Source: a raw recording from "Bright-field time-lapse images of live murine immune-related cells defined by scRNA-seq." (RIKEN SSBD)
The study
The depositors filmed single live mouse cells in bright field, then isolated each with an automated cell picker and used single-cell RNA sequencing to assign its type. One set covers three cell lines (T cell, leukemia, hematopoietic progenitor), the other primary blood cells (CD4+ T, CD8+ T, B).

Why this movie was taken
It is one of many recordings in a collection linking the label-free appearance of live cells to their sequenced type; it was not chosen for a particular event. It shows one cell typed as the T cell line, apparently imaged in a mixture of the three lines (inferred from the file name). Greyscale transmitted light, Nikon Ti2-E, 20x objective, one focal plane; brightness is optical contrast and depends on focus, not a reporter. 30 frames, 1 min apart, 0 to 29 min. The field is 32 x 32 µm, enlarged 4x to 0.08 µm per pixel, with fixed contrast and no frames dropped or averaged. The crop appears re-centred on the cell in each frame (inferred), so travel across the dish cannot be read. No treatment or control is recorded; medium, temperature and substrate are unknown.

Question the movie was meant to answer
What do the outline, surface and internal texture of a single live cell of this type look like over about half an hour, and do they change?

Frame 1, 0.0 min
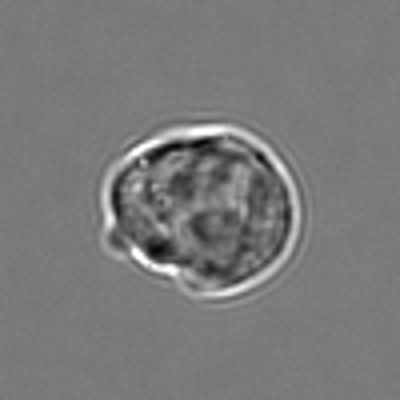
This is a single living mouse T-cell-line cell, later typed by its RNA. At roughly 16 by 14 µm it is much larger than a resting blood T cell, as expected for a line that keeps growing and dividing. In lymphocytes generally, a large nucleus fills most of the cell and a thin layer of cytoplasm holds mitochondria, vesicles and the centrosome. Beneath the membrane, an actomyosin cortex sets the shape: where it contracts the surface tightens, and where it weakens or detaches, cytoplasmic pressure pushes out a bleb. Nothing is labelled, so contrast comes from refractive index and focus. The recording asks whether outline, surface and texture hold steady or remodel over half an hour.

At the start the cell looks intact, with a continuous, sharply refracting edge, but its surface is not at rest. A small, smooth, granule-free knob protrudes from one side, probably a bleb, and a flattened stretch of margin separates it from a broader bulge, suggesting uneven cortical tension. Small refractile granules, probably vesicles or other organelles, gather in the end of the cell near the knob. The broad mottled centre probably includes the nucleus, and its darker patches could be nucleoli, though no nuclear envelope is clear. One frame cannot say whether the knob is growing or retracting.

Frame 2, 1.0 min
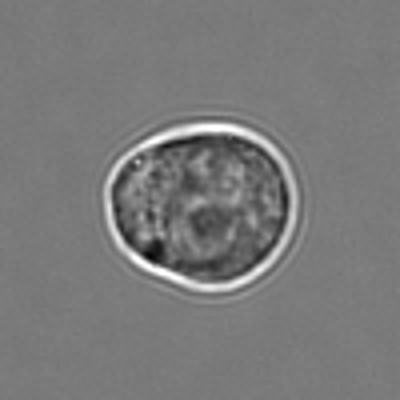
The cell has withdrawn its knob and smoothed its surface within one minute. Where the knob stood, the margin is now continuous, and the sharp step beside the broader bulge has relaxed into a shallow flat stretch. This quick reversal strengthens the reading of a bleb: in other cells, actin and myosin reassemble under the bare membrane and pull it back in about a minute or two. That is probably what happened here, although the retraction itself fell between frames. The knob could instead have turned out of the focal plane, but a refractile granule and a dark patch near the margin keep roughly their places, arguing against a large rotation.

The cell's overall size hardly changes, so it rounded up without obvious swelling or shrinkage. Inside, the small granules have rearranged, while a central dark patch now looks rounder within a paler surround, possibly a nucleolus; a slight focus shift could also sharpen it.

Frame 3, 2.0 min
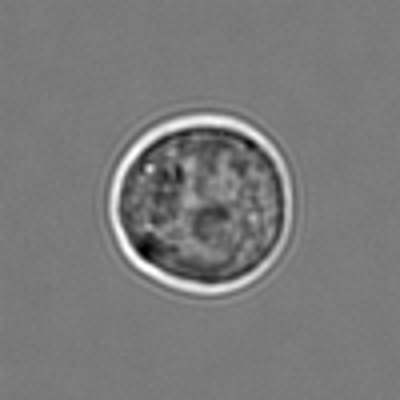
The cell keeps rounding up, and the end that carried the knob has drawn in. Its long axis shortens by roughly 1 µm while its width grows by about as much, leaving a nearly circular outline about 14.5 µm across. Projected area barely changes, so the cell has redistributed its contents rather than visibly swelling or shrinking. Cortical tension has probably become more even after the presumed bleb was withdrawn, as actomyosin pulls a loosely attached cell toward a sphere. A small tilt could also change the outline, but the bright granule and the dark patch near the margin remain recognisable, and only a faint flat stretch persists beside that patch.

Inside, granules crowd the former knob end and the opposite flank, around a smoother, paler middle that may be the nucleus. The central dark patch now looks like a crescent, so its rounder look a minute ago may have depended partly on focus; a nucleolus remains possible.

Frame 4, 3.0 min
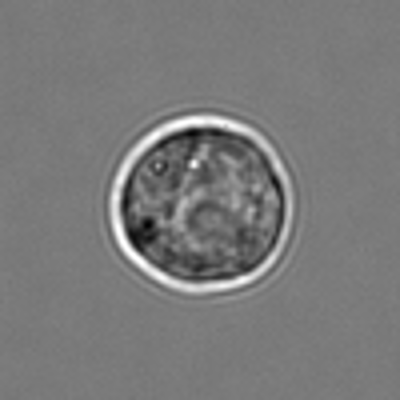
The cell holds its rounded shape, still about 14.5 µm across, while its contents rearrange, so the main activity has moved from the surface to the interior. The cortex now probably carries fairly even tension: no knob returns, though a shallow flat stretch persists on the former flattened side.

Inside, a ringed granule sits within 1 µm of where the bright granule was, and a new bright one appears about 3.5 µm away, nearer the midline. Either the old granule slipped out of focus as another came in, or it travelled inward, a distance motors on microtubules could cover in a minute. The dark patch has shifted 1 to 2 µm along the margin, with a compact dark spot now distinct beside it. Peripheral features mostly shift the same way round, but by unequal amounts, so a partial roll plus cytoplasmic movement fits better than rigid rotation.

The central crescent has faded to a broad arc inside a paler rim, which makes a compact nucleolus less certain.

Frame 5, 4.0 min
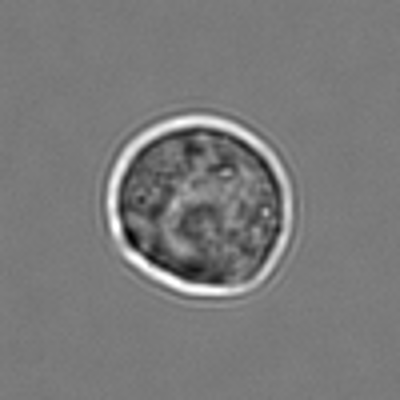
The cell breaks its brief roundness: its cortex is probably under uneven tension again, so the even state of a minute ago was short-lived. The persistent flat stretch straightens into a facet about 5 µm long, and the margin across from it straightens too, leaving a blunt, rounded corner between them. Overall size barely changes, so contents have been redistributed. Local actomyosin contraction could flatten the sides and push cytoplasm into the corner, although a small tilt or contact with the substrate could contribute. The corner lacks the clear neck of the first knob, so it is not yet a convincing bleb.

Inside, a bright granule lies 2 to 3 µm farther around the nuclear region, and a dark spot shifts about 2 µm in the same sense, if these are the same bodies. The pale-rimmed central arc stays near its place, as does the flat side, which favours cytoplasm moving around a steadier centre, probably the nucleus, over whole-cell rolling. The ringed granule is no longer distinct and may have left focus.

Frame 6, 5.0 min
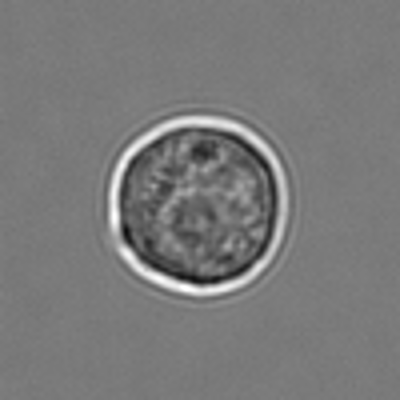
The cell has pulled its blunt corner back in and is nearly circular again, about 14.4 µm across. Both straight sides beside the corner have relaxed into shallow curves, so that distortion lasted less than two minutes, like the first knob. A cortex that repeatedly loses and regains even tension would behave this way, with actomyosin probably drawing the corner in; a tilt of the cell could contribute. The recovery is incomplete: a distinct kink remains at one end of the old flat side, and a new shallow facet appears on the opposite shoulder. The outline gives no clear sign of a volume change.

The outer contents keep turning round the cell in the same sense as a minute ago, by roughly 12 to 15°, and a dark patch near the margin moves about 1 µm with them and broadens. The kink shifts only about 4°, so the contents have probably moved past the cortex rather than with it. The bright granules that suggested this circuit are no longer distinct and may have left focus, so their own paths cannot be followed. The central arc has broken into several dark patches near the same place, perhaps nuclear texture, though a focus change could produce this too.

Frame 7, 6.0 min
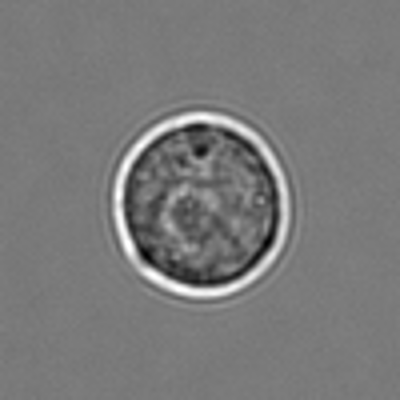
The cell keeps adjusting its surface in small ways, and this minute brings no new knob. The kink at the end of the old flat side now lies roughly 2.5 µm farther along the margin, while the dark patch across the cell stays within about 0.5 µm of its place. That mismatch argues against simple rolling in the focal plane. The cortex has probably relaxed at one end of the flat stretch, shortening it and moving its edge, though a new indentation or slight tilt is possible. The opposite shoulder has rounded out again, while a shallow facet appears on another flank.

Inside, the broad dark patch resolves into a compact dark spot about 1 µm across, probably a vesicle or other organelle, partly because focus has changed. A small ringed granule appears beside another margin, but cannot be matched to the earlier ones. The central patches again form a mottled dark area within a partial pale rim, near the same place; this recurrence favours a lasting structure, perhaps nuclear, over passing granules.

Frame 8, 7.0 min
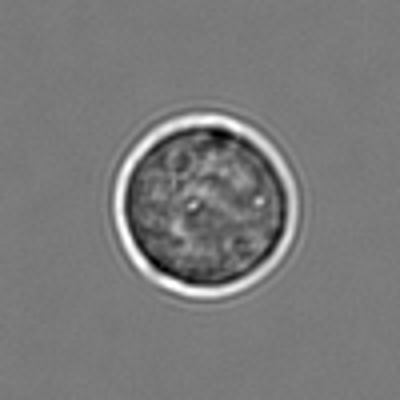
The cell is still shifting its cortical tension around the margin without producing another bleb. It widens by about 0.5 µm and one flank straightens into a facet about 6 µm long, ending in a small notch, so tension is probably uneven there. The old kink lies only about 1 µm farther along the opposite side, with its darkened margin beside it, so that feature is holding rather than dissolving. A darkened stretch of margin lies about 2 µm from the former dark spot; if it is the same body, it moved in the opposite rotational sense to the kink, which again argues against simple rolling.

Inside, two granules sharpen almost in place: the one near the margin moves about 0.5 µm or less, and a bright granule stands out in the central mottled area, where only a faint point was visible before. Both are probably vesicles or other organelles. Brightening together without travelling suggests a focus or height change rather than new arrivals. The central granule could lie above or below the nucleus, but with the pale rim now broken, the nuclear reading of this area is weaker.

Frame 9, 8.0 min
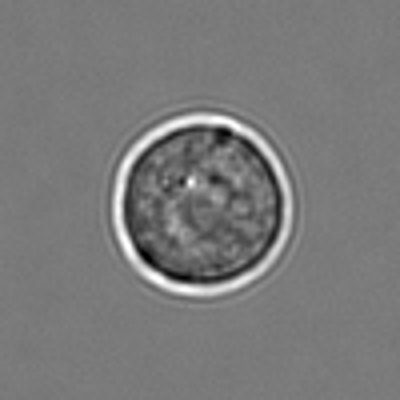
The cell's organelles are still moving while its surface settles. The bright central granule now sits about 2 µm away, still close to the midline, and if it is the same body it moved well within the range of motor-driven transport or cytoplasmic stirring. The granule near the margin has vanished, while dark spots and a faint ringed granule now lie near the bright one. A uniform focus change would not by itself shift the bright granule sideways, so real movement, partly in depth, is likely, although a different granule could have come into focus.

At the surface, the long facet has rounded slightly and the opposite kink has softened, so cortical tension is probably evening out again; the cell is about 14.2 µm across with no clear volume change. The notch persists. The dark margin beside it has become more compact and shifted only about 0.5 µm, which argues against a large in-plane roll. A partial pale arc again borders the smoother centre, mildly restoring the nuclear reading.

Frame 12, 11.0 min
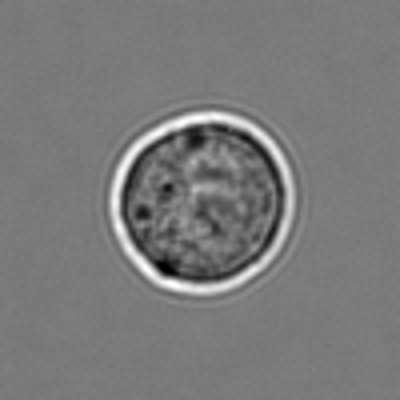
The cell is probably rolling, carrying its cortex and contents round together. Two dark patches on nearly opposite stretches of margin each shift about 2 µm, or roughly 20°, in the same rotational sense over three minutes. Most of that comes in the last minute, when the outer texture turns about 13° and the deeper texture roughly 9 to 15° with it. A separate dark spot beneath the margin turns the same way then. This weakens the earlier case against in-plane rolling, at least for this interval. A loosely attached cell could turn passively, or its own cortical forces could turn it.

Rigid rotation does not explain everything. The bright granule moves about 1.5 µm in the first minute, barely shifts in the next, then disappears as a dark spot emerges nearby. They could be one vesicle reversing contrast through focus, or two organelles.

The notch beside one patch is lost and a facet forms there, so tension is probably uneven on that side. The kink beside the other patch is not new: it is carried round with the patch, staying within about 0.6 µm of it, and sharpens. That suggests a lasting feature of this stretch, perhaps stiffer cortex or an organelle pressed against it. The smoother, probably nuclear centre becomes mottled, perhaps as a different depth comes into focus.

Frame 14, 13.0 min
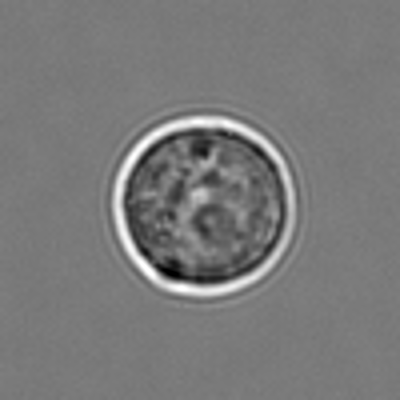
The cell's slow roll has probably paused. Relative to the cell's centre, the two dark patches on opposite margins end within about 0.5 µm of where they were; one drifts about 5° farther in the roll's sense, then swings back. Much of the cortex also relaxes: within the first minute, the facet beside that patch rounds out while the patch draws slightly inward. The kink and facet beside the other patch remain, so uneven tension, stiffer cortex or a local attachment probably persists there. Overall size barely changes, and no bleb forms.

The organelles keep moving without the shell. One small dark spot slides about 0.6 µm along the margin, shrinks, then vanishes; another fades as an elongated dark patch appears close by, and small ringed granules emerge deeper. Transport or stirring, partly through depth, probably explains this.

Near the middle, the mottling resolves through an arc into a rounded darker area about 3 µm across. Its size and place would suit a nucleolus of a growing cell, modestly reviving that reading, but a vacuole or changed focus remains possible.

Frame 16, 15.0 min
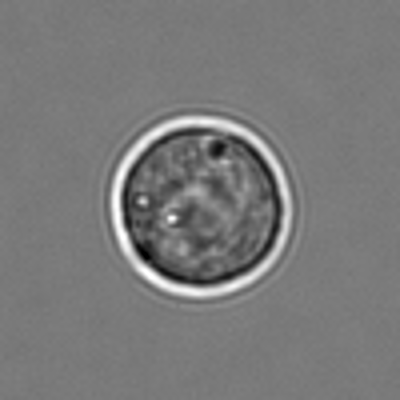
The cell rolls again, abruptly and in the opposite sense to its earlier roll, then stops. In the first minute the two dark marginal patches each swing about 20°, roughly 1.7 to 2.5 µm around the centre; in the next minute they stay within a few degrees. The interior texture turns by nearly the same angle, so this time the cell probably turns almost as one body. The patches come back close to where they lay before the earlier roll began. A rocking cell, passively moved or elastically held on the dish, would behave like this; cortical forces that switch direction are also possible.

The facet beside one patch travels with it, then softens. A fixed attachment to the dish at that spot, suggested earlier, is therefore less likely than a stiffer stretch of the cell's own cortex, or an organelle pressed against it.

After the turn stops, two small granules on one flank become bright, near places where only faint marks lay. They are probably vesicles or other organelles moving in depth, though the edge also darkens, so a focus shift may contribute. The rounded central area breaks into an arc and fades, weakening the nucleolus reading.

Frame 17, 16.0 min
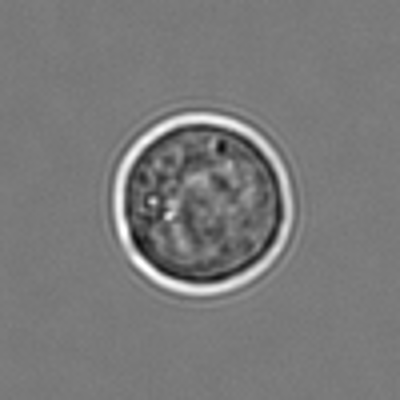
The cell's roll stays paused while its organelles rearrange. The dark patch that remains compact shifts only about 0.2 µm relative to the cell's centre, yet the two bright granules draw closer, from about 2.7 to 1.8 µm apart. The outer one moves inward about 0.7 µm and the other slightly outward. Neither a roll nor a focus change would readily bring them together, so they are probably vesicles or other organelles moved separately by motors or cytoplasmic stirring. More small dark and ringed bodies appear around them, leaving this flank granular beside a smoother centre. That would suit organelles crowded next to the nucleus, perhaps near the centrosome, though neither is identified.

The opposite marginal patch fades into a diffuse shadow while the first narrows, probably through movement in depth or a slight tilt. Beside the fading patch the margin straightens into a short facet with a kink, so cortical tension is probably uneven there again. Overall size holds, and no bleb forms.

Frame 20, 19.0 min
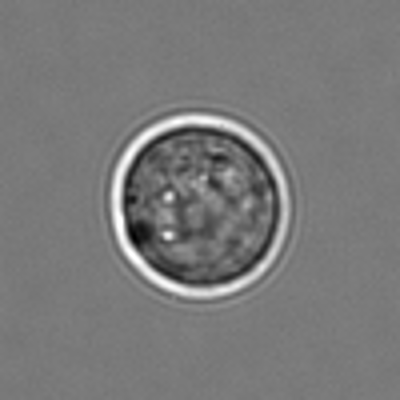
The cell smooths local kinks in its surface while organelles on the granular flank move apart. The old facet's kink first sharpens, and a second kink about 8 µm away frames a shallow bulge. Over the next two minutes both soften, but the cell is left slightly oval, about 14.8 by 14.1 µm, rather than rounder. Unevenly distributed cortical tension would explain this; there is no clear bleb neck or volume change. The old kink still lies beside the same dark marginal patch, so that stretch probably stays mechanically different while the second kink was brief.

The two bright granules, if the same bodies, separate from about 1.7 to nearly 4 µm over two minutes, then end about 3 µm apart. So their earlier approach was not lasting clustering. They brighten and fade out of step, which suggests different depths and independent transport or stirring rather than one focus shift.

Any in-plane roll is small, about 10° over three minutes. One marginal patch breaks up slightly deeper inside, while the opposite patch returns as a compact dark body about 1.5 µm across, shifted less than 10°. Tilting or organelle movement through depth is likelier. The nuclear boundary remains unclear.

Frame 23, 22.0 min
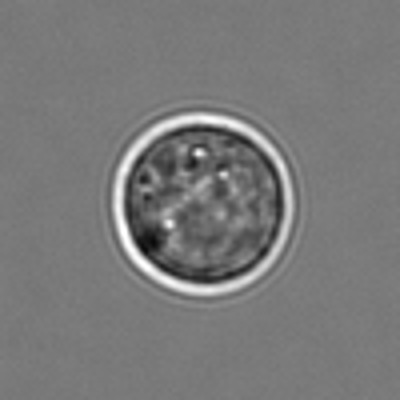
The cell keeps its surface quiet while its organelles sort into a clearer pattern. Its outline stays nearly circular at about 14.4 µm, with the slight ovalness and the last shallow facet rounding out and no bleb, so cortical tension is probably fairly even. The dark marginal body moves only about 12° around the cell, mostly in the last minute, so any roll is small.

Granules on one side change more. One stays beside the dark body, moving less than 1 µm overall, while its former partner disappears. In the first minute another brightens over 4 µm from the lost granule, then shifts under 1 µm and holds. A faint spot lay closer by, so arrival through depth is likelier than a dash across the cell. In the last minute another brightens near the margin.

A pale band, seen twice, separates this granular side from the smoother one, supporting a nucleus pushed off-centre with organelles crowded beside it. Within the smoother side, a dark-rimmed, paler disc persists for about a minute, then fades; it could be a nucleolus, but its look depends on focus.

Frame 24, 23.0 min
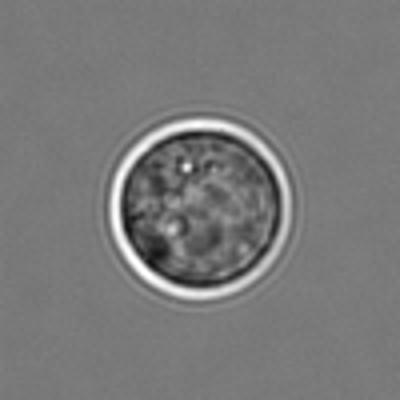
The cell keeps an even, nearly circular surface while its outer contents turn together, so this is probably a small roll with some organelle traffic added. Relative to the cell's centre, three bright granules and the dark marginal body all move the same way round. The dark body turns about 10°, or 0.9 µm, and the outer texture as a whole about 12°. Two granules on one flank turn 13 to 19°, or about 1 µm, while the granule beside the dark body turns only about 6°. One of the faster pair also moves inward about 0.5 µm as the other moves outward by about as much. A roll of roughly 10° plus independent motor transport or cytoplasmic stirring fits better than rigid rotation alone, if these are the same bodies. The sense is opposite to the abrupt turn about nine minutes earlier.

Two granules dim or broaden and two dark spots near the margin fade, while one granule stays sharp, so movement in depth is likely, though focus may contribute. The pale band breaks up, so it was probably not a fixed nuclear edge. A rounded darker area reappears in the smoother side; a nucleolus remains possible but unconfirmed.

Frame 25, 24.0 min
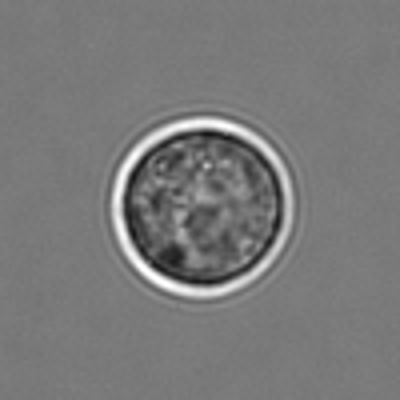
The cell probably rolls again, with a larger turn than a minute ago. Relative to the cell's centre, the dark marginal body swings about 17°, or 1.5 µm, and a dark patch on the neighbouring flank appears to turn a similar amount the same way. Their agreement favours the shell and nearby contents moving together, driven by cortical forces or passive rocking. The turn is not fully rigid: a pale spot on the opposite side hardly shifts, and the dark body ends about 0.4 µm farther inward, so some tilt or separate organelle movement is likely.

The bright granules can be matched in two ways. Either both turned with the roll, the brighter one fading into a ringed granule near the margin, or that one moved about 1.5 µm against it. The first needs less independent transport, but one-minute gaps cannot settle it.

The cortex stays nearly even, without a bleb or clear size change. The rounded dark area breaks into angular patches, weakening the nucleolus reading, although changed depth could also alter it.

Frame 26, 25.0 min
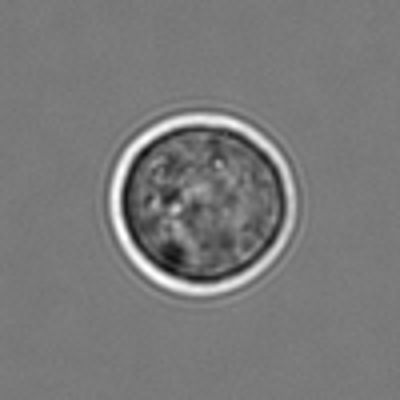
The cell's roll has probably paused while its cortex becomes uneven again. Relative to the cell's centre, the dark marginal body stays within about 0.2 µm of its place, yet one shoulder straightens into a facet about 5 µm long between two blunt corners. The cell widens by roughly 0.4 µm across, with no bleb neck or clear swelling. Local actomyosin tension could flatten that stretch and push cytoplasm to either side, though a tilt could contribute.

Organelles move without the shell. The bright granule nearest the facet broadens and shifts about 0.9 µm around the cell, so part of its apparent turn a minute ago may also have been its own transport. On the granular flank, a second bright granule and dark patches stand out where only fainter texture lay, probably vesicles or other organelles entering focus.

The pale streak beside the dark body persists, but the angular central patches largely fade, so the nucleolus reading remains weak.

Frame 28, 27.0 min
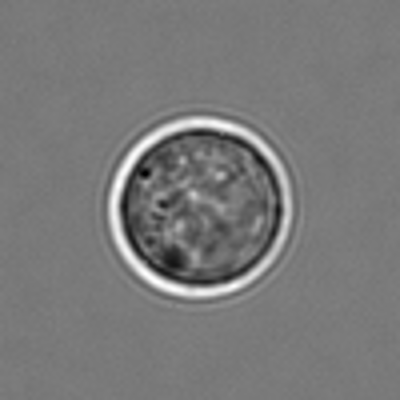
The cell evens out its cortex again while organelles on the granular flank keep rearranging. The facet on one shoulder rounds out within a minute. A shallower one appears briefly on the opposite shoulder, then relaxes, leaving a nearly circular cell about 14.5 µm across. Actomyosin probably rebalanced the tension; no bleb or clear size change appears.

The roll stays essentially paused. Relative to the cell's centre, the dark marginal body shifts about 0.4 µm in the first minute, then holds. The bright granule near the old facet moves about 1 µm in the opposite rotational sense, then nearly stops. Opposed movements favour local transport or stirring over rigid rotation, though a tilt could contribute.

On the granular flank, one bright granule disappears as nearby dark spots sharpen and shift. In the last minute a very dark spot, about 1 µm across, stands out near the margin. It could be one of two earlier spots, each about 1.7 µm away, or a vesicle arriving through depth. A bent pale band persists near the middle, but the nuclear boundary remains uncertain.

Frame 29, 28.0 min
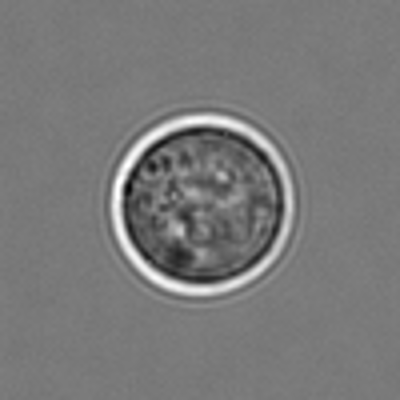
The cell keeps its cortex even and its roll paused, so organelle movement is again the main activity. Its outline stays nearly circular at about 14.5 µm, with no bleb. Relative to the cell's centre, the dark marginal body and the bright granule near the old facet each shift only about 0.3 µm.

The granular flank changes most. Three dark spots now form an arc just inside the margin, and another darkens the margin itself. The nearest is about 0.6 µm from the very dark spot seen a minute ago, while the marginal one is about 2 µm from it, so a short inward move is the simpler match. The spot farthest along the arc sits almost exactly where a bright granule was, probably one vesicle reversing contrast as its depth changed. A ringed granule also appears deeper inside. Transport or stirring through depth could explain these changes, though the softer marginal body suggests a focus shift or tilt contributes.

The bent pale band breaks up, so the nuclear boundary remains unconfirmed.

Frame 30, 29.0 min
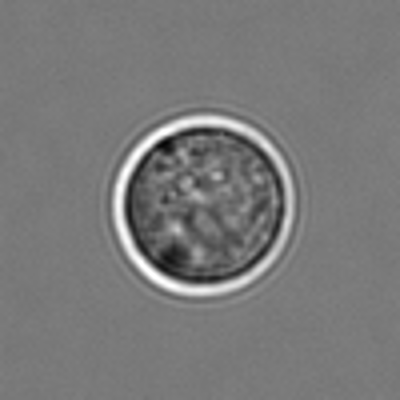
The cell ends the recording intact and nearly circular, still about 14.4 µm across, with organelle movement again outpacing change at the surface. The dark marginal body and the bright granule near the old facet each shift about 0.5 µm, but in opposite senses around the centre. Because both move toward the same side of the cell, a slight tilt or cytoplasmic drift fits better than an in-plane roll.

On the granular flank, the sharp arc of dark spots breaks into fainter patches and the darkened margin clears. A larger dark body now lies against the margin, about 1.4 µm from the nearest earlier spot. That vesicle may have moved outward, or another organelle may have arrived through depth; a focus shift may also contribute. A pale oblong bordered by darker bands replaces the rounded ring in the smoother side, so the nucleolus reading stays unconfirmed.

Over half an hour, the presumed bleb, the blunt corner and most facets proved transient, with no clear lasting change in size. The exception was the kink beside the dark marginal body, which followed that body for most of the recording, until about 21 min, and has since smoothed out.

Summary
This living T-cell-line cell is probably shaped by a contractile actomyosin cortex around a pressurised interior, while motors and cytoplasmic stirring move its organelles. At 0 min it was about 16 by 14 µm, with a small, smooth knob, probably a bleb, that was gone by 1 min. In other cells, blebs retract over 1 to 2 min as a cortex re-forms inside them and contracts (PMC4632591). The cell rounded up by 2 to 3 min, formed a blunt corner at 4 min and lost it by 5 min. Later facets came and went, including one at 25 min that had relaxed by 27 min, which suggests cortical tension repeatedly became uneven and rebalanced. One kink lasted: from about 3 to 21 min it stayed beside the same dark marginal body as that body moved round the cell. The cell ended nearly circular at about 14.4 µm, with projected area unchanged within about 3%.

The cell rocked rather than rolled steadily. It turned about 20° one way over 8 to 11 min, mostly in the last minute, swung about 20° back at 13 to 14 min, then turned about 25° in the first sense at 22 to 24 min. Small granules shifted, appeared and faded throughout, often out of step with these turns. Focus and depth changes could explain some of this, although the rim's contrast stayed steady after the first minute, so large focus drift is unlikely. No nuclear boundary or nucleolus was confirmed.

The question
The movie answers the question clearly for the outline, partly for the surface and internal texture, and only for this one cell. The outline changes from irregular, with a knob (0 min), to nearly circular (5, 13, 23 and 29 min), with brief departures at 4 and 25 min and a slight oval at 19 to 20 min. The surface is mostly smooth, and only the first knob resembles a bleb. The texture is mottled and granular and changes within a minute, as at 15 to 16 and 27 to 29 min, but one focal plane cannot separate organelle movement from tilt or focus. This smooth, quiet outline should not be taken as typical: three other cells of the same line in the collection keep an irregular, changing outline for the whole half hour, and a few cells cannot show which features mark the type.

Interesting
1. The strongest shape changes come in the first five minutes, and milder facets follow. The cell could be recovering from handling, or this could be ordinary fluctuation. The three other T-line cells examined do not settle in this way, which weakens a general recovery effect. Confidence is high for the pattern in this cell and low for the cause. Filming many cells at set times after plating, with actin and membrane labels and with or without myosin inhibition, would test it.

2. Opposite marginal patches and the interior swing about 20° together at 13 to 14 min, undoing the turn of 8 to 11 min and returning close to the earlier orientation. Passive rocking, an elastic hold on the dish or reversing cortical forces could do this. Confidence is high for the turn and low for the driver. Fast 3D imaging with surface beads, myosin inhibition and fixed-cell controls would help.

3. A kink follows one dark marginal body for most of the recording and fades after about 21 min, as the body comes to lie clear of the margin. The body may press on the cortex or mark a stiffer stretch, although its own refraction could sharpen the edge. Confidence is moderate for the association and low for the cause. Actin, membrane and organelle labels would test it.

4. Granules often crowd one side beside a smoother region (16, 22 and 27 to 29 min). This could reflect an off-centre nucleus with organelles gathered near the centrosome, which is tethered to the nucleus in resting lymphocytes (PMC4802043). Confidence is low to moderate. DNA, centrosome, lysosome and mitochondrial labels would test it, and microtubule disruption would test whether transport maintains it.

